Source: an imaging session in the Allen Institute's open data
# Deep visual cortex stayed sharp while the mouse ignored its task

Forty-five minutes into a visual task, a mouse stopped answering but kept running. Six minutes later it stopped running and began to answer again. Five minutes after that it did neither. Without anyone planning it, the animal had separated two things that usually go together: being aroused and doing the job.

The excitatory neurons deep in its primary visual cortex followed arousal. They responded as strongly as before, and identified the images as well, while the mouse ran with a wide pupil and let nine changes in ten go by. When it settled down and performed well, they lost a third of their response. The most fragile part was the late phase, after the first 150 milliseconds. That phase also shrank over the hour in which the mouse first saw these pictures.

## The cells and the experiment

The 48 neurons lay 375 micrometres below the surface, about the level of upper layer 5. Pyramidal cells there combine input from the thalamus and the upper layers and send the result to other cortical areas and to subcortical targets. These cells carried the calcium indicator GCaMP6f and were imaged 31 times a second in one male mouse, 114 days old, in the Allen Institute's Visual Behavior project.

A natural image flashed for 250 milliseconds every 750 milliseconds, and the mouse earned water by licking when the image changed. A few flashes were omitted. The mouse knew the task but had never seen these eight images. Grey screen preceded and followed the hour of work, and ten showings of a 30-second film ended the session. The mouse coped with the new images at once. In the first 45 minutes it reported 119 of 140 changes and licked to 3 of 20 sham changes, though premature licks cut short two trials in three.

Responses are given as percentage rises in fluorescence, after removing the glow of the neuropil, the surrounding mesh of axons and dendrites. A bright background makes the percentages small, so comparisons matter more than absolute sizes. All measurements come from this one session, and none of the proposed mechanisms was tested in it.

## 1. Response strength follows arousal more than performance

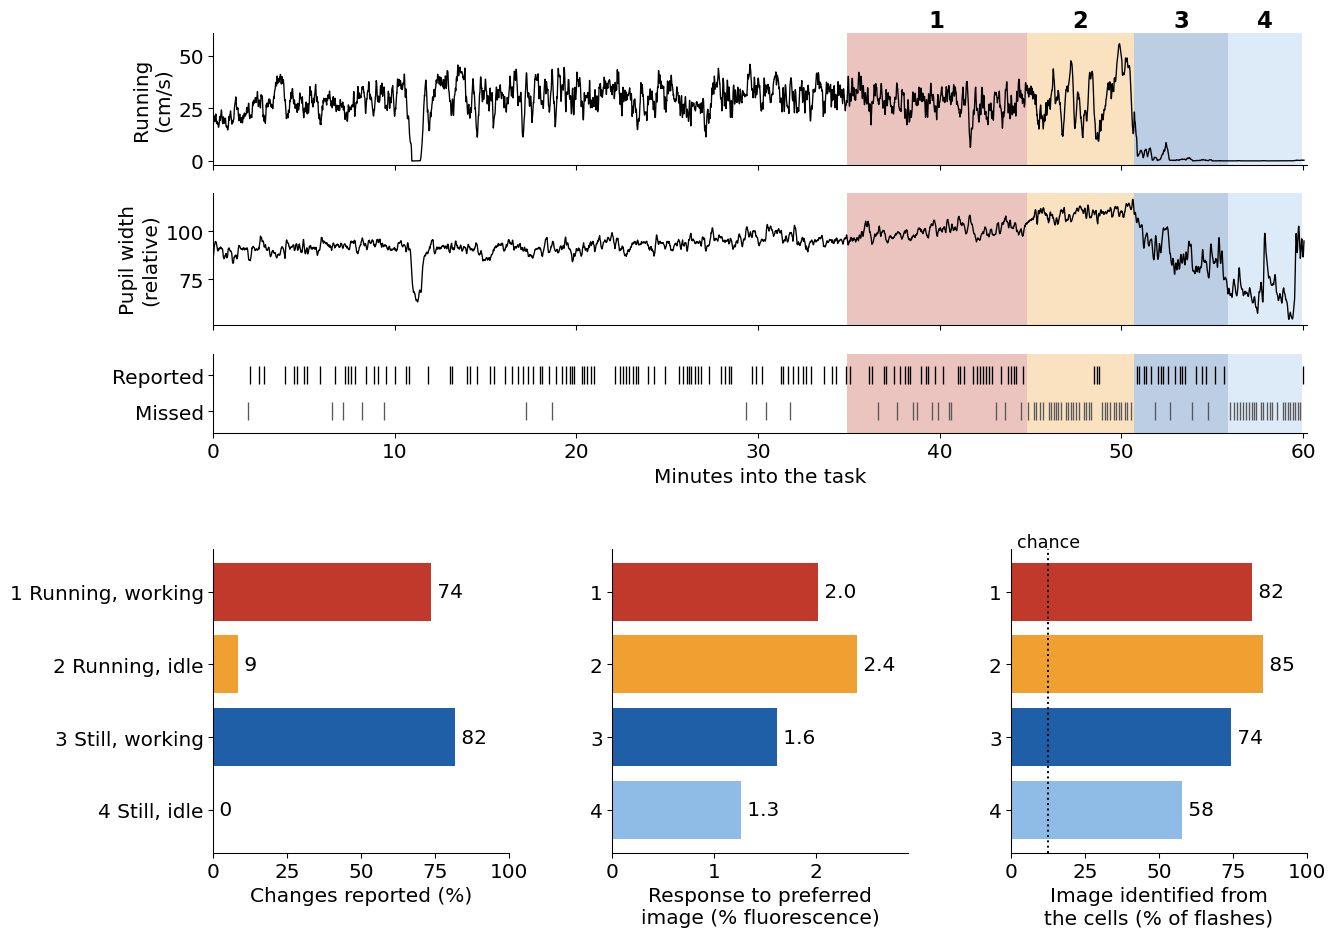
The figure marks four consecutive spells. Running and working, the mouse reported 31 of 42 changes. Running but idle, meaning that it seldom licked, it reported 3 of 35. Still and working, it reported 18 of 22. Still and idle, it reported none of 24.

Thirty-nine cells had shown a preferred image before these spells began. Their mean responses to it in the four spells were 2.0%, 2.4%, 1.6% and 1.3%. That is the order of pupil width, which stood at 100, 109, 89 and 71 relative to the first spell. The two running spells did not differ reliably, as three cells supplied most of the rise. The clear step came between the second and third spells: as success rose from 9% to 82%, 30 of the 39 cells weakened.

The information in the population followed the same pattern. A readout trained on the first 35 minutes named the image on 82%, 85%, 74% and 58% of single flashes, against 12.5% by chance. It correctly named the new image on 25 of the 32 changes missed by the running, idle mouse, and on 13 of the 18 reported by the still, working mouse. So the lapse did not arise because these cells lost the picture. More probably the circuits that turn a picture into a lick had stopped acting on it.

Running alone drove few cells. While the mouse ran before the task, two cells produced nine-tenths of the activity on the grey screen. Most others were nearly silent, and slightly more active after the task, when it sat. Arousal seems to scale their visual input.

Some results qualify this reading. Each spell happened once. The eyelids narrowed as the mouse settled, and its gaze shifted. With gaze matched, the loss from running to stillness was a fifth to a third, depending on how gaze was measured. Engagement may also contribute something: late in the running period, changes that were reported drew about 1.6 times as much activity in large calcium transients as changes that were missed, although mean responses did not differ reliably.

Stronger visual responses during locomotion are well known. They are often attributed to neuromodulators and to VIP interneurons, which release pyramidal cells from inhibition. That account is incomplete, because other inhibitory classes also become more active when a mouse runs during visual stimulation (Pakan and colleagues, eLife, 2016).

## 2. The late response wanes over the hour and collapses at rest

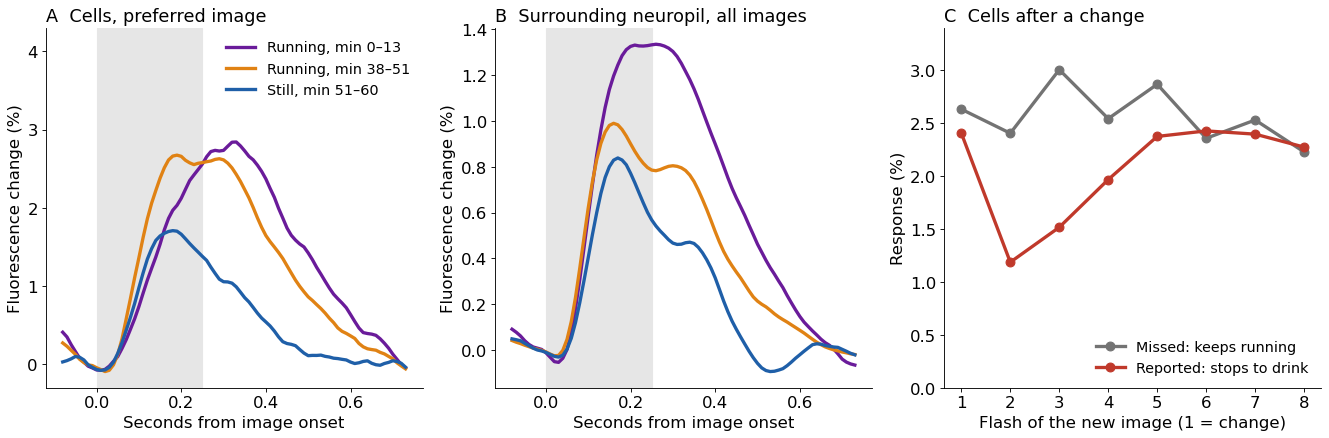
Thirty-seven cells had a clear onset response over the session as a whole. In the first 13 minutes, their average signal kept climbing throughout the flash and peaked at 330 milliseconds (panel A; grey marks the image). By minutes 38 to 51, with the mouse running at the same speed, it rose faster and levelled off at 190 milliseconds, at much the same height.

The response can be divided into an early part, added in the first 150 milliseconds, and a late part, added in the next 150, allowing for the indicator's decay. Between those two periods the early part held up, going from 2.2% to 2.8%. The late part fell from 2.3% to 1.4%, and declined in 25 of the 37 cells. The neuropil, which pools many neurons, changed in the same way (panel B). It lost 13% of its signal at 150 milliseconds and 39% at 300.

The pupil widened over this time, but the late part declined in 28 cells even with pupil and speed accounted for. A simple loss of focus would have scaled both parts together. Nor did the clocks drift apart, since the neuropil began to rise at the same moment in both periods.

Stillness then removed most of the remaining late response. The early part fell by 37% and the late part by about 87%, with 33 of the 37 cells losing late activity. The neuropil also acquired a small rebound about 640 milliseconds after each flash began, which was absent during running.

Both effects have precedents. Electrical recordings show that neurons in mouse visual cortex respond transiently at rest and in a sustained way during locomotion (Horrocks and colleagues, Nature Communications, 2024). In monkey temporal cortex, familiarity reduces the late phase of responses, though over days to weeks (Koyano and colleagues, Science Advances, 2023).

A plausible guess is that the early part reflects feedforward input, while the late part needs recurrent excitation and a relaxation of inhibition, which both novelty and arousal supply. VIP interneurons in the upper layers are driven by novel images in this task and suppressed by familiar ones (Garrett and colleagues, eLife, 2020). The cells here may show the first hour of becoming familiar. No familiar images were shown for comparison, however, so satiety or time on task could also explain the slow change.

## 3. What looks like adaptation comes with the stop to drink

After a reported change, the cells responded well to the first flash of their preferred image and poorly to the next two, falling from 2.4% to about 1.4% (panel C above). That resembles ordinary adaptation. Yet by the fifth to eighth flashes the response was back at 2.4%, with the same image still repeating. The dip appeared in 33 of 37 cells, across 122 reported changes. It coincided with the mouse braking to about 3 centimetres a second to drink, before returning to 37.

The 53 changes missed during the running period provide a control. The images repeated in the same way, the mouse ran on, and there was no dip: 2.6% on the first flash, 2.7% on the next two and 2.5% later. Nor was there a dip when the mouse was already still and collected its water. Drinking shifted the brain sideways by a similar 4 to 5 micrometres in both states, which argues against a movement artefact. Responses also fell during halts for unrewarded licks, but the 40 flashes in halts without licking showed no clear dip. The likely cause is a brief fall in cortical gain when the animal switches from running to licking.

The cells' preferred responses therefore adapted little over the first eight flashes. Four cells actually responded significantly less to the change than to later repeats, and only two responded more. The wider tissue did mark the change. The neuropil response was 58% larger on the first flash than on the fifth to eighth, and the cells' large transients were also about 1.6 times as strong. Much of the change signal may lie in the surrounding network and in occasional bursts, while the average response of these cells goes on reporting which image is present.

## 4. Cells keep their preferences while their strengths shift

The neuropil responded to all eight images, by 0.7% to 1.2%. The cells embedded in it were much choosier. Forty-five of the 48 distinguished the images better than expected from shuffled labels. Of the 37 with clear onset responses, 29 responded to only one or two images, and each image recruited between 6 and 13 cells. The exact counts depend on how much neuropil is removed. With too little removed, almost every cell appears to respond to most images.

Preferences were largely in place from the start. Twenty-seven of the 37 cells had the same best image in the first and second halves of the running period. That is close to the 29 that agreed between interleaved sets of trials, where little but noise should differ. Agreement fell to 19 in the final still period, when responses were weak and trials few.

Strength was less stable. Nine cells responded progressively more to their best image, and four progressively less. One grew from 4% to 14% for its favourite and acquired a 7% response to a second image that it had at first ignored. Another held its favourite near 2.6% while its response to a second image grew from 0.4% to 3.1%.

The field of view drifted about 33 micrometres sideways during the session and most cells brightened, so changing focus may explain some of the growth. Focus cannot easily raise one image's response while sparing another's in the same cell. The probable arrangement is a stable pattern of inputs, with changes in excitability, gaze or synaptic strength deciding which of the weaker inputs reach threshold.

## 5. A flash recruits cells in order, and its end recruits a second wave

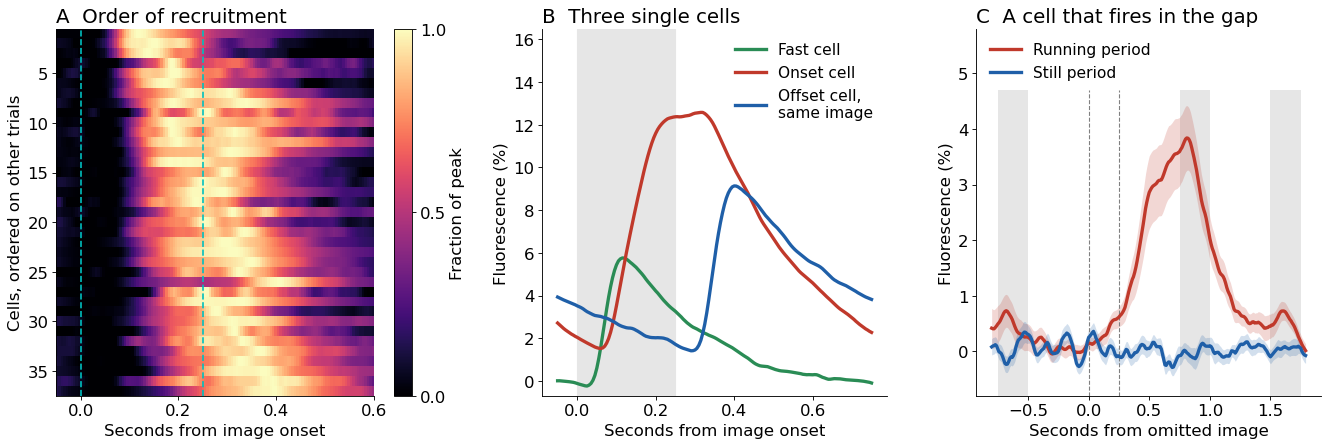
The cells did not respond together (panel A; dashed lines bound the image). Allowing for when the microscope scanned each one, they reached half their peak between about 70 and 215 milliseconds after onset, with a median of 130. Absolute times are uncertain by about one imaging frame, 32 milliseconds. The order was repeatable, with a rank correlation of 0.88 between separate sets of trials and 0.82 between earlier and later trials.

Three cells led the rest, reaching half their peak at about 70 milliseconds. One of them (green in panel B) was unusual in other ways too. It responded more weakly to a change than to repeats, and it responded strongly when the mouse was still. Such a cell might be driven fairly directly by the thalamus, while the slowest cells wait for activity to build up in the cortex.

Eight cells responded when an image disappeared, reaching half their peak 70 to 115 milliseconds after its end. These responses did not occur at the corresponding moment of an omitted flash, so they required an actual image. Most were selective. The strongest offset cell rose by about 7% at the end of one particular image, while a neighbour 80 micrometres away responded to that image's onset (panel B). Together they marked the beginning and end of the same picture. One cell responded only at offsets, and did so for seven of the eight images.

The other seven offset cells also had onset responses, nearly always to different images. A receptive field with light and dark subregions would behave this way, because the return to grey reverses the local contrast step. Rebound from selective inhibition is another possibility. Either way, the grey interval begins with fresh activity specific to the picture that has just gone.

## 6. A few cells fire when an image fails to arrive

Omitting a flash lowered the population's activity by about a third, but three cells became reliably more active. Two others also rose, but they were the pair that fired on steady grey anyway. In the clearest of the three (panel C above), the signal reached half its peak 420 milliseconds after the image was due. It climbed until the next image arrived and then fell away.

During the running period this cell produced a transient on 38 of 123 omissions, or 31%, compared with under 1% of ordinary flashes. Grey screen alone was not enough. While the mouse ran in front of steady grey before the task, the cell was active in only 1.5% of equally long intervals.

The response depended on state. The cell fired on none of 19 omissions that fell during brief halts, and on none of 36 in the final still period, although it had already been weakening before then. A second cell behaved similarly, whereas the third kept responding at rest.

In the upper layers, excitatory cells show little omission activity in this task, and the ramping of VIP cells during omissions is weak when images are novel (Garrett and colleagues, 2020). These deep cells are thus a small exception, on the first day with new pictures. The mouse had met omissions in four earlier sessions, so the cells could be signalling a broken expectation. A simpler mechanism fits too. Each flash might leave behind both slow excitation and briefer inhibition, so that the cell escapes only when the next flash is late.

## 7. A film reveals quiet cells, and their responses grow with arousal

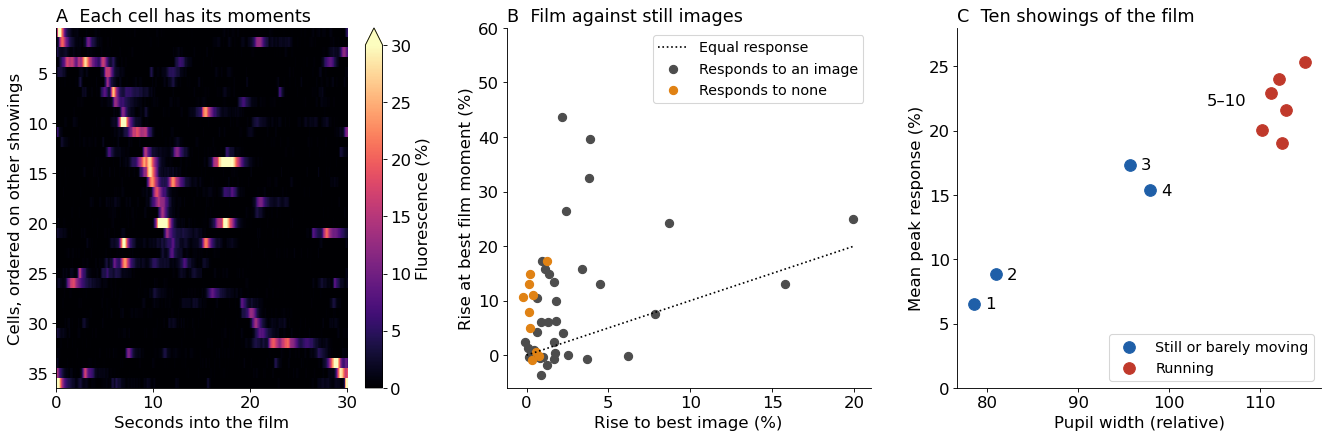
The task used little of these cells' range. Thirty-one of the 48 produced their largest transient of the session during the five minutes of film. Thirty-six responded reliably and strongly, each staying above half its peak for a median of only one second in thirty (panel A).

Measured over about a quarter of a second, and with running and pupil similar, the median cell rose by 6.1% at its best film moment and by 1.2% for its best image (panel B). Nineteen cells exceeded 10% in the film, and only two did so for an image. Seven of the ten cells with no clear image response had strong film responses. Their silence in the task probably meant that eight pictures did not contain what they were tuned to. The film offers both motion and many more patterns, and it came last, when most cells had brightened. The session cannot say which mattered.

The film also ran the arousal experiment in reverse (panel C). The mouse sat with a small pupil through the first two showings, and responses at each cell's best moment averaged 7.7%. In the next two its pupil widened while it barely moved, and they reached 16%. In the last six it ran, and they reached 22%. Thirty-four of the 36 cells were stronger in the last six showings than in the first two. The best moments mostly reflect the running showings, however, and activity over the whole film rose less, about 1.7-fold.

Responses thus fell as the mouse settled during the task and rose as it roused during the film, which steady bleaching or drift cannot explain. More than half of the recovery came before sustained running began, and all of it came with no reward on offer. The eyelids opened as the pupil widened, so some of the gain may arise at the eye. In this mouse, the stimulus determined which deep cells responded, and arousal seems to have done much to set how strongly and for how long.

